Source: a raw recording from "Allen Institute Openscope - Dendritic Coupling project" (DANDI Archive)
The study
Awake head-fixed mice, free to run on a wheel, watch visual sequences while a dual-beam two-photon mesoscope records two depths of visual cortex at once. It asks whether coupling between apical dendrites and cell bodies depends on how well visual input matches predictions.

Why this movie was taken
It is one of many recordings, not chosen for what it shows, and may be uneventful. Female mouse 698808 (Rbp4-Cre;Camk2a-tTA;Ai93, 112 days old), posteromedial visual area; GCaMP6f in layer 5 pyramidal neurons, brighter when calcium rises with activity. Left: nominal depth 12 um, aimed at apical dendrites. Right: 319 um, aimed at cell bodies. Contrast is fixed but set separately per panel; a bright cell can ghost at the same spot in the other panel. 160 frames, 0 to 50.11 s, each averaging 3 raw frames taken at 9.5 Hz, so fast events are blurred; motion-corrected and denoised by the authors. Scale not recorded. Movies, with 1 s blanks between: 'worms' reversed then forward 0.7-9.7 s; 'worms' forward then reversed 10.8-19.8 s; 'flower' forward then reversed 20.8-29.8 s; 'Touch of Evil' forward 30.8-39.8 s; 'flower' forward 40.8-49.8 s. Recorded running speed is 0 throughout.

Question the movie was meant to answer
How does calcium activity in each plane behave during forward and reversed natural movies, and is it related between planes?

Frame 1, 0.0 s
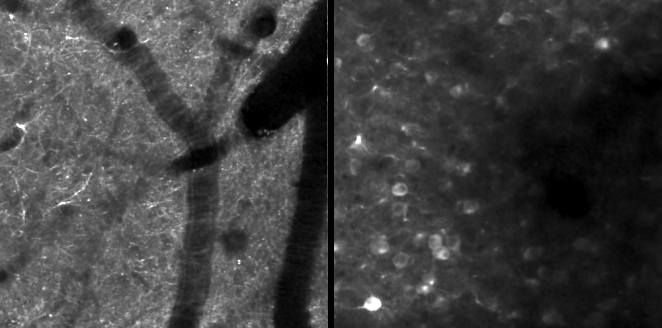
Layer 5 pyramidal neurons, the main output cells of cortex, are seen here at two levels. Their apical dendrites climb to the surface and branch into tufts in layer 1, where feedback from other areas arrives, while inputs nearer the cell body largely drive its spiking. In earlier work, back-propagating spikes and dendritic calcium spikes link the two compartments, and the experiment asks whether that link shifts when visual input breaks predictions, as a reversed movie might.

In the superficial plane, GCaMP6f fills a dense mesh of fine processes, with a few brighter dendrite-like branches and many puncta, probably tuft segments cut by the thin optical section. Surface vessels carry no indicator and so appear as dark branching trunks. In the deep plane, many cell bodies are rings because the indicator stays out of the nucleus. The large vessels overhead probably absorb light and dim much of the tissue beneath, so darkness there does not mean silent neurons.

The mouse is stationary and the first movie has not begun, so this is a baseline. A few somata are much brighter than their neighbours, one apparently filled throughout, but a single frame cannot separate activity from strong expression. Nor can it show which tuft branch belongs to which cell body.

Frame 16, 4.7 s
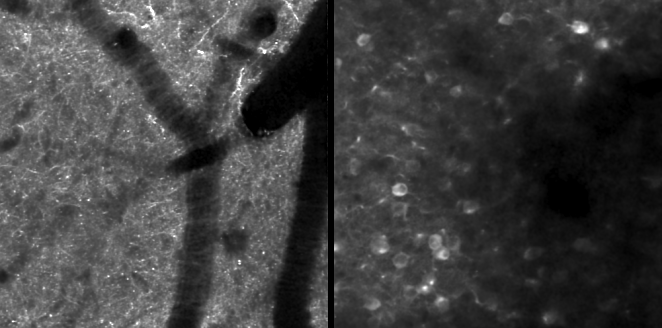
Individual layer 5 neurons fire in brief, sparse episodes while the reversed 'worms' clip plays, and layer 1 dendrites join some of them. The closest early pairing comes at 0.9 s: an upper-left soma and short layer 1 branches just beside its lateral position brighten together, peak at 1.3 s and decline by 1.6 s. They may be one cell and part of its tuft. Another soma, at 3.8 s, brightens without an obvious bright tuft.

A larger event follows at 4.4 s. Several separate layer 1 branches, dark at 3.8 s, are already at their peak, while a soma at about the same lateral position has not changed. That soma rises sharply only at 4.7 s, when more branches light between the arms of the upper vessel. Somatic calcium signals rise more slowly than dendritic ones in visual cortex (PMC6974354), but no rise at all while the branches peak leaves it uncertain that they share a cell.

A short deep process beside the first branches brightens in step with them, and another rises with the second group. Neither lies exactly under a lit branch, so they are probably real dendrites, perhaps trunks of the active tufts, rather than ghosts.

Two of the brightest somata at 0.0 s, and the bright branches above, had largely faded by 0.6 s, so they were active rather than just strongly labelled. Single events cannot be tied to the movie.

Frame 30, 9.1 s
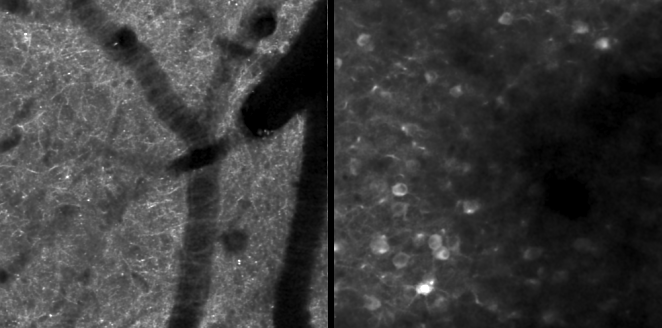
A layer 1 tuft fires a second time in this interval, and tuft and soma calcium come apart. The branches that lit at 4.4 s are dark again by 5.4 s, while the soma nearby peaks at 5.0 s and takes until about 6.0 s to halve. Thin dendrites clear calcium faster, or later somatic spikes may not have invaded the tuft.

At 7.9 s the same branches relight, and the short deep process beside them relights in the same samples. This repeat makes the deep process a good candidate for the tuft's own trunk. The bright soma of 4.7 s stays low at 7.9 s and rises only modestly at 8.5 to 8.8 s, once the branches have dimmed, so it may belong to another cell.

A second set of layer 1 branches, spread over the left and centre, lights at 7.9 s too. A compact deep spot flares with them, without a lit branch at its own position, so it is not a ghost. A lower-left soma follows, peaking at 8.2 s.

Elsewhere, different somata take turns at 5.4, 5.7, 6.6 and, strongly, 9.1 s, none with an obvious tuft directly above, and an isolated layer 1 branch lights at 8.5 s.

If the clip's halves are equal, playback turned forward near 5.2 s, but firing stays sparse with no population-wide shift.

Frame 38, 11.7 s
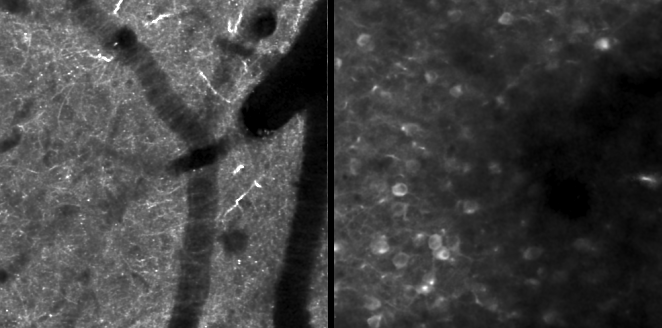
Several layer 1 dendritic branches light up together soon after the next 'worms' clip begins at 10.8 s, in the most widespread tuft event so far. They are at baseline at 10.7 s, begin brightening at 11.3 s and are very bright by 11.7 s, in one group around the upper vessel fork and another beside the lower vessel trunk. This could be one broad tuft in a dendritic calcium spike or a spike burst, or tufts of several neurons driven together. One coincidence with movie onset cannot show a visual response.

No soma rises with comparable strength below. A bright soma near the upper group holds steady throughout, so it did not obviously fire with them. However, an elongated deep process in the shadowed tissue brightens over the same frames; no lit branch lies at its matching position, so it is probably not a ghost. It may be a dendrite of a participating cell, but the link is untraced.

The soma that flared at 9.1 s had largely faded by 10.1 s.

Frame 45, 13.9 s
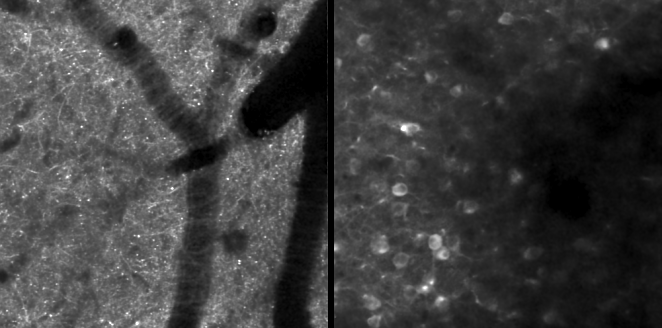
A layer 5 neuron fires strongly at 12.3 s, and a layer 1 tuft lights in the same averaged sample. Calcium floods its soma, neighbouring dendrites and a process below it, while a long curved branch and several finer ones beside the upper vessel brighten overhead. Both signals persist at 12.6 s; by 13.2 s the tuft is dark and the soma mostly decayed. A spike burst invading the tuft, or a dendritic calcium spike driving a burst, could produce this pairing. However, the branches lie well to one side of the soma with no traced trunk, so two coactive neurons remain possible.

The earlier layer 1 branches dim by 12.0 s and are gone by 12.3 s. The elongated deep process fades with them, consistent with a shared source. At 12.0 s, thin deep dendrites light without a bright soma, probably belonging to a cell body outside this section. By 13.9 s, two other somata have brightened without an obvious tuft.

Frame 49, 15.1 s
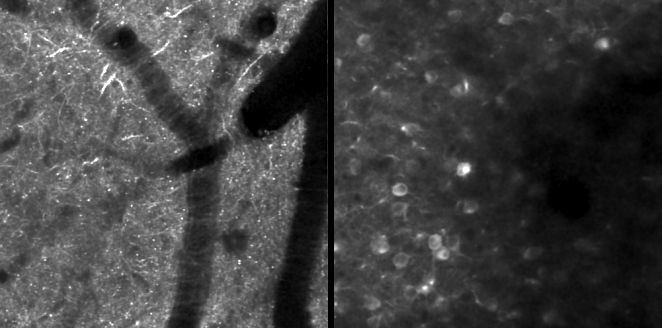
Layer 1 dendrites become active in two successive groups, and a deep layer 5 neuron fires alongside them. A long branch beside the large vessel is perhaps slightly raised at 14.5 s and clear by 14.8 s, when one mid-field soma starts to brighten. By 15.1 s that soma is intensely bright, while a second set of branches has lit on both sides of the upper vessel and the first branch persists.

The staggered onsets suggest at least two tufts recruited within about 0.3 s, although one tuft engaged branch by branch is possible. The soma probably fired a burst, but most of the branches lie well to one side of it, so its own tuft remains unidentified. A short deep process lights with the second group without a matching superficial branch, so it is probably a dendrite rather than a ghost.

Activity is also brief elsewhere: an isolated layer 1 branch flashes only at 14.2 s, and the two somata bright at 13.9 s fade. If the clip's halves are equal, reversal comes near 15.3 s, so it cannot have caused this.

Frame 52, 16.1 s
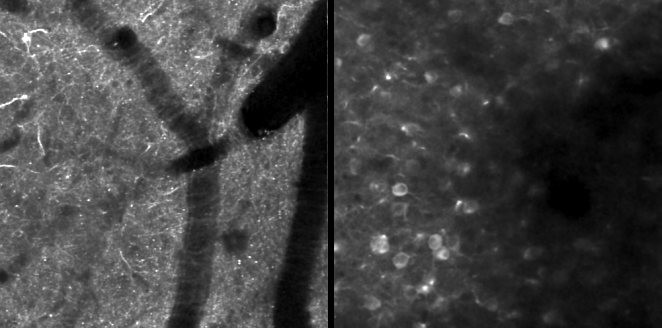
Layer 1 activity moves to different dendrites here, so one set of tuft branches shuts down as another is recruited. The branches flanking the upper vessel dim by 15.4 s and fall further by 15.8 s. The bright mid-field soma decays alongside them, a little more slowly, and the short deep process that lit with the second group fades too, as expected if they share a source.

By 15.8 s, separate branches farther to the left light up, and by 16.1 s several are brilliant, including a forked one. Some of these, and a few in the centre, are the same branches that lit at 7.9 s, and the same compact deep spot flares with them again. A tuft and a deep structure firing together twice are good candidates for parts of one neuron, the spot perhaps being its trunk or part of its soma. The lower-left soma that joined at 8.2 s brightens again, more modestly. The remaining branches are new, so probably at least two tufts are active, and several other small deep processes rise over the same samples without lit branches at their matching positions.

If reversal came near 15.3 s, this recruitment followed it by about half a second. The repeat of a combination seen at 7.9 s, away from any such reversal, argues against reading it as a prediction-error response.

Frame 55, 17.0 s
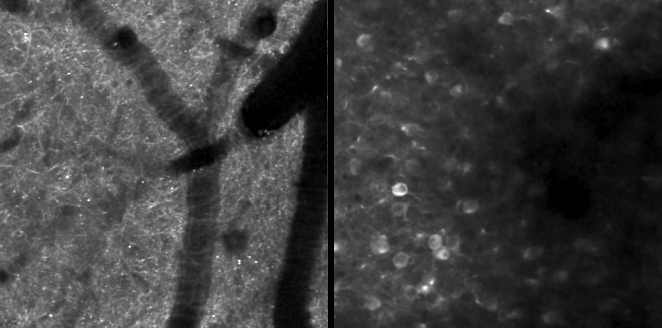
The layer 1 tuft event ends here, and a layer 5 soma fires as it collapses. The branches that were brilliant at 16.1 s are mostly back near baseline by 16.4 s, and several compact deep spots and short processes fade over 16.4 to 16.7 s. This shared decline strengthens the idea that they are dendrites of the same active cells. The modestly brightened lower-left soma dims too.

A different soma, a steady ring at 16.1 s, jumps at 16.4 s, peaks at 16.7 s and is decaying by 17.0 s, probably after a short spike burst. No bright tuft accompanies its peak. Dendritic and somatic spikes in one cell are coupled within milliseconds, so a lag of about 0.3 s argues against this being the same event, although that tuft could still be this cell's.

By 16.7 s a deep process near the upper edge and a few fine layer 1 branches by the upper vessel brighten weakly; any link is untraced. If playback is now reversed, it brings no sustained rise in either plane.

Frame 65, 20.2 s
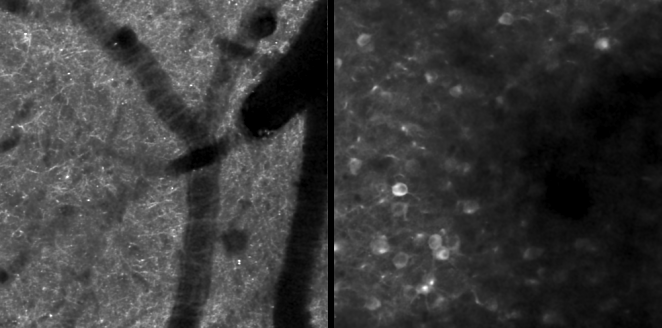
A layer 5 neuron fires a brief, strong episode late in the clip, and layer 1 dendrites become active in the same sample. At 18.6 s the brightest ring-shaped soma, probably the one that fired near 16.7 s, floods with calcium along with a neighbouring process. It stays as bright at 18.9 s and is back near its 18.0 s level by 19.2 s, suggesting a short spike burst. A mid-field soma, apparently the one that burst at 15.1 s, flares at 18.9 s, one sample later, without an obvious tuft.

A few layer 1 branches and spots brighten almost directly above the first soma at 18.6 s and dim by 19.2 s. The nearest spots may include a soma ghost, but branches farther out cannot. They are candidates for this cell's own tuft, though still untraced.

Deep processes also light without a bright match above: one from 17.6 to 18.0 s, another near the upper bright soma at 18.0 s. Both are probably dendrites. The process near the upper edge is dim by 17.6 s.

A left-side soma brightens abruptly at 19.9 s, just as the clip ends, and is already fading at 20.2 s in the blank. One event cannot show that it responded to the movie stopping.

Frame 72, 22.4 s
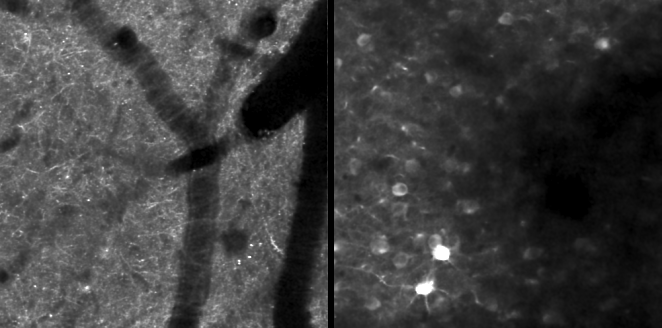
Two neighbouring layer 5 neurons fire together strongly at 22.4 s, about 1.6 s into the 'flower' clip. Calcium floods both somata and reveals processes radiating from them, including a long one curving away from the lower cell. These are probably basal dendrites carrying back-propagating spikes from a burst. The lower cell had a separate, weaker episode at 20.8 s, largely over by 21.4 s, in which the upper cell took no part; the upper one brightens slightly at 22.1 s. Shared input or recurrent excitation could synchronise them within one sample, yet a soma touching the upper cell does not flare, so recruitment is selective.

No broad tuft lights overhead; the layer 1 spot directly above the lower soma is probably its ghost. A branch beside the large right-hand vessel does light at 22.4 s, but far to the side and untraced.

Earlier, one straight layer 1 branch appears at 21.1 s, peaks at 21.4 s and fades by 21.7 s. A bright body cut by the left edge of the deep plane, with a slender process, rises and falls in the same samples. It lies well away from the branch, so neither is the other's ghost, and it may be the parent cell. The lower cell's 20.8 s flare coincides with clip onset, but blurred timing cannot establish a visual response.

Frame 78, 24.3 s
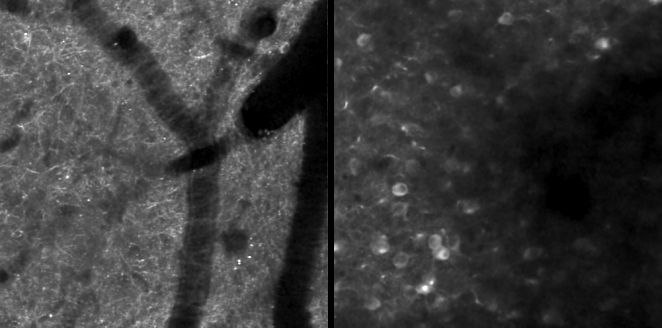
The two neighbouring neurons stop their strong burst and clear calcium here, with no sign of a comparable second burst. The radiating processes dim markedly by 22.7 s and are mostly lost by 23.0 s, while the somata decay more slowly. The upper cell regains its dark nucleus by 23.0 s, and the lower keeps a bright core through 24.3 s. Thin dendrites have more membrane per volume, so they probably extrude calcium faster, which supports that explanation for the earlier tuft–soma mismatch. The layer 1 spot above the lower soma has gone, as expected of a ghost.

The branch beside the right-hand vessel persists at 22.7 s and fades over the next two samples, broadly alongside the pair but still unassigned. At 23.0 s another soma flares briefly as a layer 1 branch lights by the upper-left vessel, offset and untraced. A lower-left soma follows weakly at 23.3 s. At 24.3 s a short layer 1 branch and a separate deep process light at non-matching positions, so neither looks like the other's ghost. Activity remains sparse during forward 'flower'.

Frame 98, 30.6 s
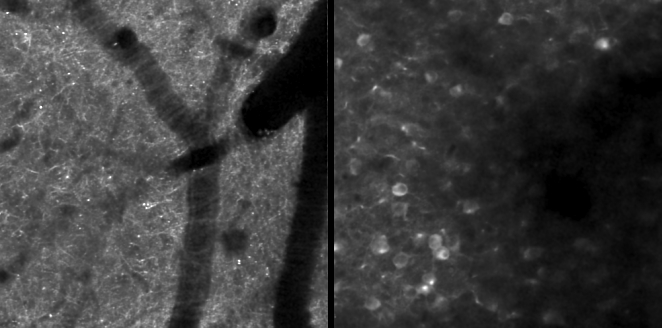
A layer 1 tuft seen active twice before fires a third time, together with the same deep structure. At 26.2 s branches at the left and centre light at once, most of them among those lit at 7.9 s and some also at 16.1 s. The compact deep spot flares in the same sample and outlasts them slightly, with calcium still high at 26.5 s. Three matching events make this the best candidate so far for two levels of one neuron, although no trunk is traced. The lower-left soma that joined the earlier two events stays quiet, so it is probably a separate cell.

If the halves are equal, playback reversed near 25.3 s, about 0.9 s before this event. The pair that burst at 22.4 s does not visibly repeat that burst, and neither plane shows a sustained rise.

By 27.4 s those branches are quiet, and others flank the upper vessel. A soma lying laterally among them brightens modestly, making it a candidate source. An elongated deep process flares at 27.1 s and again at 28.4 s, the second time without a comparable tuft event.

At 30.6 s, in the blank, a string of layer 1 puncta is bright beside the lower vessel trunk, perhaps spines or beads along one neurite, and a few deep cells rise slightly. Such activity needs no movie, so ongoing internal input probably contributes.

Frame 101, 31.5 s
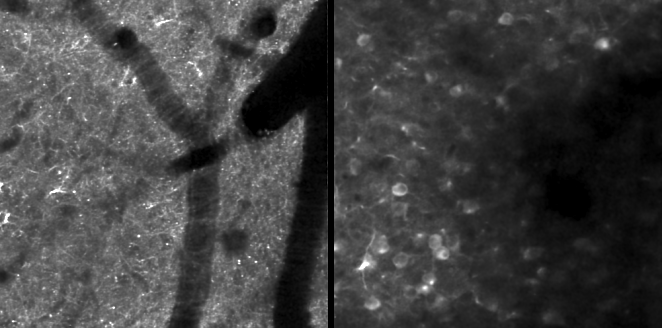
Layer 5 tufts and a deep neuron become active together soon after 'Touch of Evil' begins at 30.8 s. By 31.2 s, layer 1 branches at the left and a cell body in the lower-left deep plane are rising; by 31.5 s both are intense, and calcium reveals slender processes extending up and down from the body. A burst that invades the dendrites could explain this. The left branches lie only a modest distance from this cell and share its onset, making them good candidates for its tuft, though untraced. No lit branch matches the body's position, so it is not a ghost.

A second set of branches flanking the upper vessel lights strongly only at 31.5 s, probably another tuft recruited later. One small deep process brightens too, without a clear partner.

The puncta string fades by 30.9 s. Tufts also lit soon after the 'worms' onset at 10.8 s, but not broadly at 20.8 s, so an onset response remains unproven.

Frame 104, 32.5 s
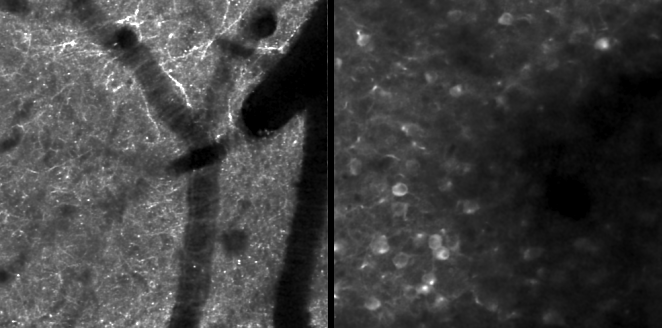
The active layer 5 dendrites at 31.5 s shut down, and about a second later a different, much wider set of layer 1 branches is recruited. By 31.8 s the left branches have halved while the lower-left cell keeps most of its calcium; it falls to about a third of its peak at 32.1 s and is near baseline by 32.5 s. A slower decline in the soma is expected, since somatic calcium signals in layer 5 cells decay more slowly than dendritic ones (PMC6974354), so a common source remains possible, though untraced. The branches flanking the upper vessel fade too.

New branches along both sides of that vessel are clear by 32.1 s, and by 32.5 s the activity is stronger and reaches toward the large right-hand vessel. A dendritic calcium spike or spike burst spreading through one broad tuft could do this, as could several tufts sharing layer 1 input. No soma rises comparably; the parent cells may lie deeper or in vessel shadow. An upper-left soma brightens modestly at 32.5 s, offset from most branches.

Separately, a thin lower-left branch lights from 31.8 to 32.1 s. A mid-field soma flashes at 31.8 s, and a long thin layer 1 branch crossing its lateral position lights over 31.8 to 32.1 s, so this may be another cell and its tuft.

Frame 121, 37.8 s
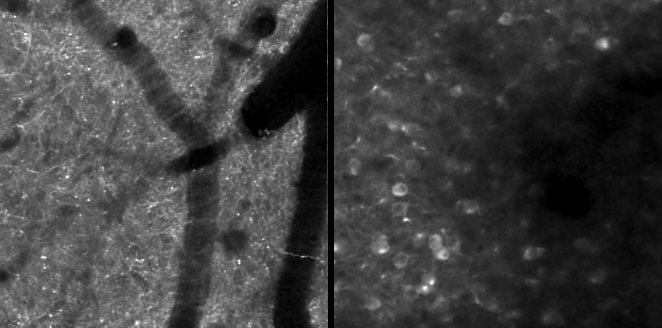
The broad layer 1 tuft event at 32.5 s ends by 33.4 s, and forward 'Touch of Evil' does not sustain it: layer 5 activity returns to small, separate episodes. The upper-left soma dims over the same interval, a weak hint that it took part.

A lower-left soma rises abruptly at 32.8 s, peaks at 33.1 s and declines slowly, with small further rises at 33.7 and 35.3 s, until about 36.2 s. A single burst would clear sooner, so it probably kept firing. A small deep process flares at 33.4 s, and scattered layer 1 branches on both sides of the lower vessel trunk light at 33.4 to 33.7 s, without a strong soma.

At 35.0 s the straight layer 1 branch of 21.4 s becomes intense again, and the body at the left edge of the deep plane lights with its slender process in the same sample. This second pairing strengthens the case that they belong to one cell. The branch has largely faded by 35.9 s, whereas the edge cell still holds about half its peak. They lie apart, so the branch is not a ghost, but a bright layer 1 spot matching the edge cell probably is.

By 37.8 s, a thin beaded neurite lights across the large right-hand vessel, so it probably runs above it, and a deep soma at a similar level but well to its left brightens. They are coactive but untraced; the neurite could be an axon.

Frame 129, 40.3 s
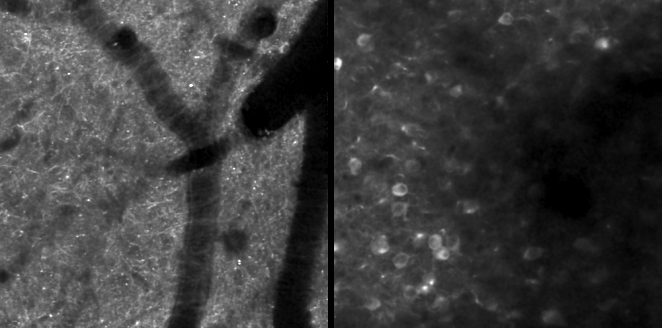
A layer 5 neuron in the vessel-shadowed tissue fires at 38.1 s as a scattered set of layer 1 dendrites becomes active around its lateral position. Its soma rises from near invisibility, and short branches light between the lower vessel trunk and the large right-hand vessel. This is a reasonably aligned candidate for a soma and its own tuft, though still untraced. The nearest layer 1 spots could be the soma's ghost, but the branches farther out cannot. A curved branch left of the trunk lights too, perhaps from another cell. All are quiet by 38.8 s, and this hidden cell confirms that shadowed tissue is not silent.

The beaded neurite and the soma coactive with it at 37.8 s also fade, with no further clue to a link.

A mid-field soma then fires alone: at 39.1 s calcium fills it and its proximal processes, falling to a third by 39.4 s, with no tuft response overhead. At 40.0 s, just after the clip ends, a left-side soma brightens, the same one that did so at 19.9 s as another clip ended. It did nothing at the clip ends near 9.7 and 29.8 s, so an offset response is only a possibility. A left-edge cell lights strongly at 40.3 s, so somatic firing continues without a movie.

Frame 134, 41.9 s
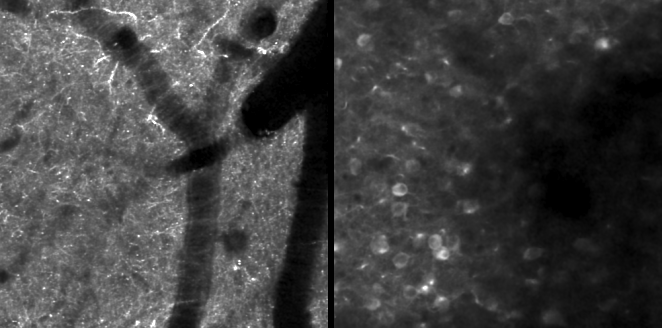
Layer 1 dendrites around the upper-left vessel switch on abruptly at 41.9 s, about 1.1 s into the second forward showing of 'flower'. The branches are near baseline at 41.6 s, then calcium fills long and forked segments on both sides of the vessel within one averaged sample. Such near-synchrony suggests a dendritic calcium spike or a spike burst invading one broad tuft, though several tufts remain possible.

Part of this tuft, between the arms of the vessel, was active at 4.7 s, and a short deep process below it that rose then rises again now. No lit branch lies at its matching position, so it is not a ghost and is a candidate trunk. The large soma that brightened at 4.7 s stays quiet this time, so it is probably not the parent cell. A small mid-field soma brightens in the same sample. It has fired before without these branches, so this may be coincidence.

The first forward showing, from 20.8 s, evoked no broad tuft event at this point, so this is not a reproducible response to the same images.

Before this, the left-edge soma stays bright through 41.0 s, then declines to dim by 41.9 s, while the left-side soma has already faded. A few layer 1 branches beside the lower vessel trunk brighten by 41.6 s, apparently separately.

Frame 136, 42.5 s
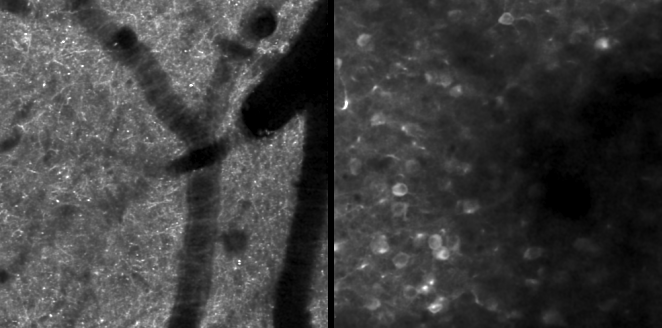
The layer 1 tuft event ends as abruptly as it began, and forward 'flower' does not sustain it. Branches on both sides of the upper-left vessel dim together at 42.2 s and are close to baseline by 42.5 s. This shared decline fits one brief dendritic calcium spike or spike burst, followed by rapid calcium clearance from thin branches, although several synchronised tufts remain possible. The small mid-field soma that brightened with them also fades by 42.5 s, which keeps it a candidate source without tracing the link.

As the tuft shuts down, a hooked deep process at the left edge appears at 42.2 s and becomes intense by 42.5 s. No comparably bright branch lies above it, so it is probably a real dendrite, perhaps of a cell just outside the field. A left-side soma and another near the lower edge brighten modestly by 42.5 s without a new broad tuft event, so activity again passes to a different small set of cells.

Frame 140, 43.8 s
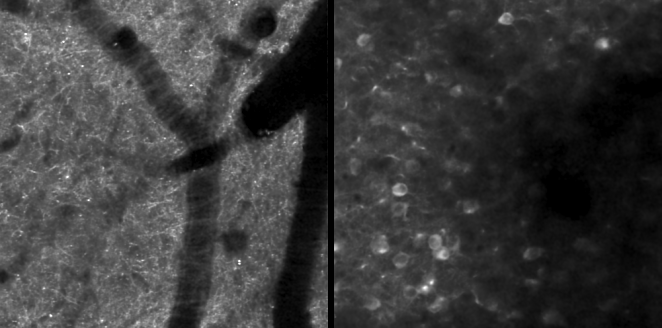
Several layer 5 neurons fire almost together here, the strongest near the upper edge. At 42.9 s calcium fills its soma, hiding the dark nucleus, and spreads into short radiating processes, as expected of back-propagating spikes in a burst. A lower-right soma flares in the same sample, while the left-side soma, already rising at 42.5 s, peaks. The upper cell stays bright at 43.2 s and regains its ring by 43.8 s; the other two are nearly clear by 43.5 s.

A short layer 1 branch lights close to the upper cell's lateral position at 42.9 s, but slightly offset, so a ghost is less likely. It fades at 43.2 s while the soma stays intense, again suggesting faster clearance in thin dendrites or failed invasion. It is a candidate tuft segment, untraced.

The left-side soma is the same cell that flared at 23.0 s. It fires about 2.1 s into this forward 'flower' and did so about 2.2 s into the first, with no comparable event at any other time so far. This makes it the best candidate here for a response locked to an image in the clip, though two events could still be chance. The neighbouring pair of 22.4 s does not repeat its burst at the matching moment.

The hooked process has dimmed sharply by 42.9 s.

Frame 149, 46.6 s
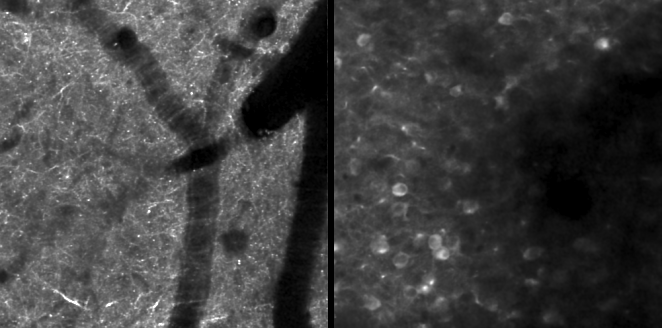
Layer 1 dendrites switch on together across much of the field after about 2 s of relative quiet. They are near baseline at 46.0 s. By 46.6 s, calcium fills a thick branch near the lower-left edge, others along the bottom, a long branch at the left, and fine segments and puncta around the upper vessel and beside its trunk. The puncta are probably spines or branches cut in cross-section. A spread this wide suggests several tufts driven together, although a dendritic calcium spike in one very broad tuft is possible.

No soma flares comparably. A deep process below and to the left of the upper vessel's right fork brightens without a clear lit match above, so it may be a participating dendrite, untraced. The upper cell of the 42.9 s burst keeps dimming.

Playback is forward throughout this clip, so such a broad event needs no reversal. Before it, a layer 1 spot and a deep process at the far right flash separately near 45.7 s.

